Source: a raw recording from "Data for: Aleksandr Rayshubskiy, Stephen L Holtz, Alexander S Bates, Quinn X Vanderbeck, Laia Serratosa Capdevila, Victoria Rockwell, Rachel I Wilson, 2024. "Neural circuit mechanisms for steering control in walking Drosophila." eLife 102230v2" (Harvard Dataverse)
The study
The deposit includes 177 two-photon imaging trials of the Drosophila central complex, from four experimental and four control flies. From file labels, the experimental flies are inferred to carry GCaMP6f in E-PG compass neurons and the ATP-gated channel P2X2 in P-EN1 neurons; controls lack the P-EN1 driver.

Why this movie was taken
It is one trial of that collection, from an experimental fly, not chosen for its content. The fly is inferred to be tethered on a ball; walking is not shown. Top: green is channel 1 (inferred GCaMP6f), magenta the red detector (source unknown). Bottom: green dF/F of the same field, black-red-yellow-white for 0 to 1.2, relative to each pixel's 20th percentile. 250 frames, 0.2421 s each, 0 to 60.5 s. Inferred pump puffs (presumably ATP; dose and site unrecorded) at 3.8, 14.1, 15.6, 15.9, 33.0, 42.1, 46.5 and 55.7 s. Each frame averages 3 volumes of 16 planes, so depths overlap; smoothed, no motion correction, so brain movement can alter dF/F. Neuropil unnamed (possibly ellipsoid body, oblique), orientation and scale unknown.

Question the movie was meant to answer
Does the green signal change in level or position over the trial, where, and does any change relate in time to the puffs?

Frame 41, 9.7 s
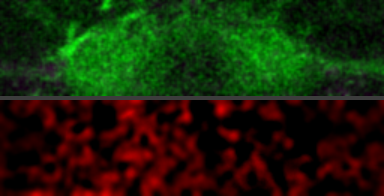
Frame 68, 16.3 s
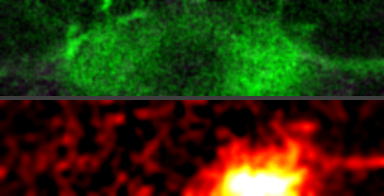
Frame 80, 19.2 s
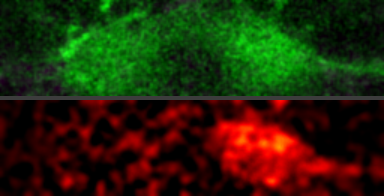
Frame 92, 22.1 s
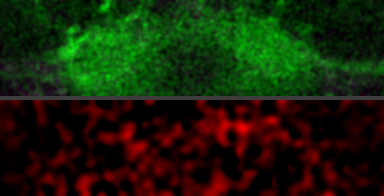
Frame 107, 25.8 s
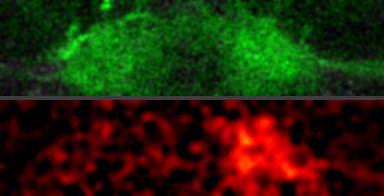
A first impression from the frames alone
Puffs send E-PG activity to one repeated destination, not by a cumulative step. Seen: after each isolated puff and the close pair, activity appears along the same lower edge within about half a second. The starting state varies widely: near silence (3.8, 14.1 s), weak (42.1 s), moderate in the upper flank (33.0 s) or full strength in the upper and middle flank (46.5, 55.7 s). The 15.6 and 15.9 s pair arrives when the lower edge has just been active, yet activity builds there again and spreads into the middle flank, with no sign of a further step toward the opposite flank. Established: P-EN1 neurons normally shift the bump relative to its current place. Inference: ATP may drive a fixed subset of P-EN1 cells near the pipette, so the puff writes a location rather than a turn. The field boundary cuts off the lower edge, so differing endpoints beyond it could be hidden.

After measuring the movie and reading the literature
Puffs send the compass signal to one place
In this fly each of six separate puffs moved the internal compass activity to the same edge of its ring within about 0.7 seconds, and another fly shows this from varied starting places, a tendency the authors already state in their methods.

The fly's compass is a ring of E-PG neurons in which one patch of activity, the bump, marks heading. P-EN1 neurons normally nudge the bump round the ring as the fly turns. The first reader proposed that puffs here send it to one place instead of moving it by a set step.

The observation holds. After 6 of 6 isolated puffs the lower edge of the right flank brightened, peaking 0.47-0.67 s later at nearly the same horizontal position, while the upper flank fell. No frame among 161 away from puffs shows that paired change. The one close pair raised an already active lower edge to 1.93 without a move toward the left flank. Movement was mostly under one pixel.

The interpretation is not settled by this movie. Only two isolated puffs have a clear starting bump, both in the same place, so a fixed step would look identical; the centroid slope, 0.44, is neither flat nor one. Moving the pipette, or unwrapping the separate planes, cannot be done here. Flies 17 and 23 do not discriminate either. Fly 19 does: in 5 of 5 puffs the bump began at the top, left or bottom of the ring and ended at the lower right or bottom, with resultant length 0.44 before, 0.98 after and 0.31 for the step (permutation p=0.008). Two of two controls without the P-EN1 driver lack a common puff-locked map, though one gives a weak common endpoint from dim starts (0.69, p=0.13).

Relocation after puffs is seen in 4 of 4 experimental flies opened; a fixed destination is shown in one. That a fixed set of P-EN1 cells near the pipette drives one sector while competition silences the rest is inferred. Projection could flatter the result: planes are merged, the field cuts the lower ring, and about a quarter to a third of the post-puff signal lies in the bottom 12 rows. In this movie a different choice of ring centre lowers the endpoint agreement to 0.67.

The finding is not new. The source paper's Methods say that within an experiment the bump 'tended to jump to the same location in every trial', and that puffs were timed by hand to exploit this. That timing also makes starts selected, not random. What is left is a formal test of destination against step and the effect of closely spaced puffs, for which one fly and one pair are too little. Earlier work by Green and colleagues is the likely origin but could not be opened. I score it low: real, probably read correctly, already stated by the authors.

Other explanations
1. Fixed step from a similar start. Not excluded in flies 22, 17 or 23; excluded in fly 19 (5 puffs). The authors timed puffs to maximise jumps, which narrows starts. About 0.1 as the general rule.

2. Endpoints differ below the field and look alike through truncation and plane merging. Roughly a quarter of the post-puff signal hugs the bottom edge. Fly 19, with much of the lower ring in view, still spans 37 degrees of endpoint. About 0.15 as a partial contributor.

3. Brain movement or pressure artefact. Against: small shifts, opposite changes in two parts of one flank, flat left flank, no common map in controls. For: the one spontaneous lower-edge look-alike is a moved frame (53.9 s). About 0.02.

4. A real turn by the fly. Walking not shown; timing and genotype dependence argue against. About 0.03.

5. Control-like chance. Control fly 01 gives endpoint resultant 0.69 (shift p=0.13, map p=0.08, step-permutation p=0.04) from starts that are all dim, so weak common endpoints can appear without the driver.

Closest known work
PMC12279373 (opened, the nearest): the source. Same data, and it states same-location jumps in words. Left over: a phase test of destination against step (one fly here) and closely spaced puffs (one pair here).

PMC5440168, Turner-Evans 2017 (opened at keywords): P-EN control of E-PG bump movement; no puff-destination result in the passages read.

PMC10881397, Westeinde 2024 (opened at keywords): ATP/P2X2 in the bridge, but for PFL2 cells, with turning as readout.

PMC10881393, Mussells Pires 2024 (opened at keywords): the passages read displace the bump by jumping a visual bar, not by ATP.

Green et al. 2017 and 2019 (not opened): probably the closest precedents, since the source cites 2019 for the puff method and jump. The ids I tried from memory were unavailable, so this is a lead, not tested.

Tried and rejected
Centroid regression in the main movie: slope 0.44, r=0.82, neither flat nor unit; starts vary too little. Step-permutation p for flies 22 and 17: set aside because most starts are near silent. Fly 17 was first read as agreeing with a fixed destination (0.81 to 1.00); withdrawn after restricting to clear starts. Motion as cause: rejected. Total-change statistic: puff-locked change exceeds the null in 4 of 4 experimental movies, 0 of 2 controls. Control fly 04 keeps its bump through puffs (clear starts n=6, step resultant 0.99), as expected without the driver. Searches did not return Green et al..

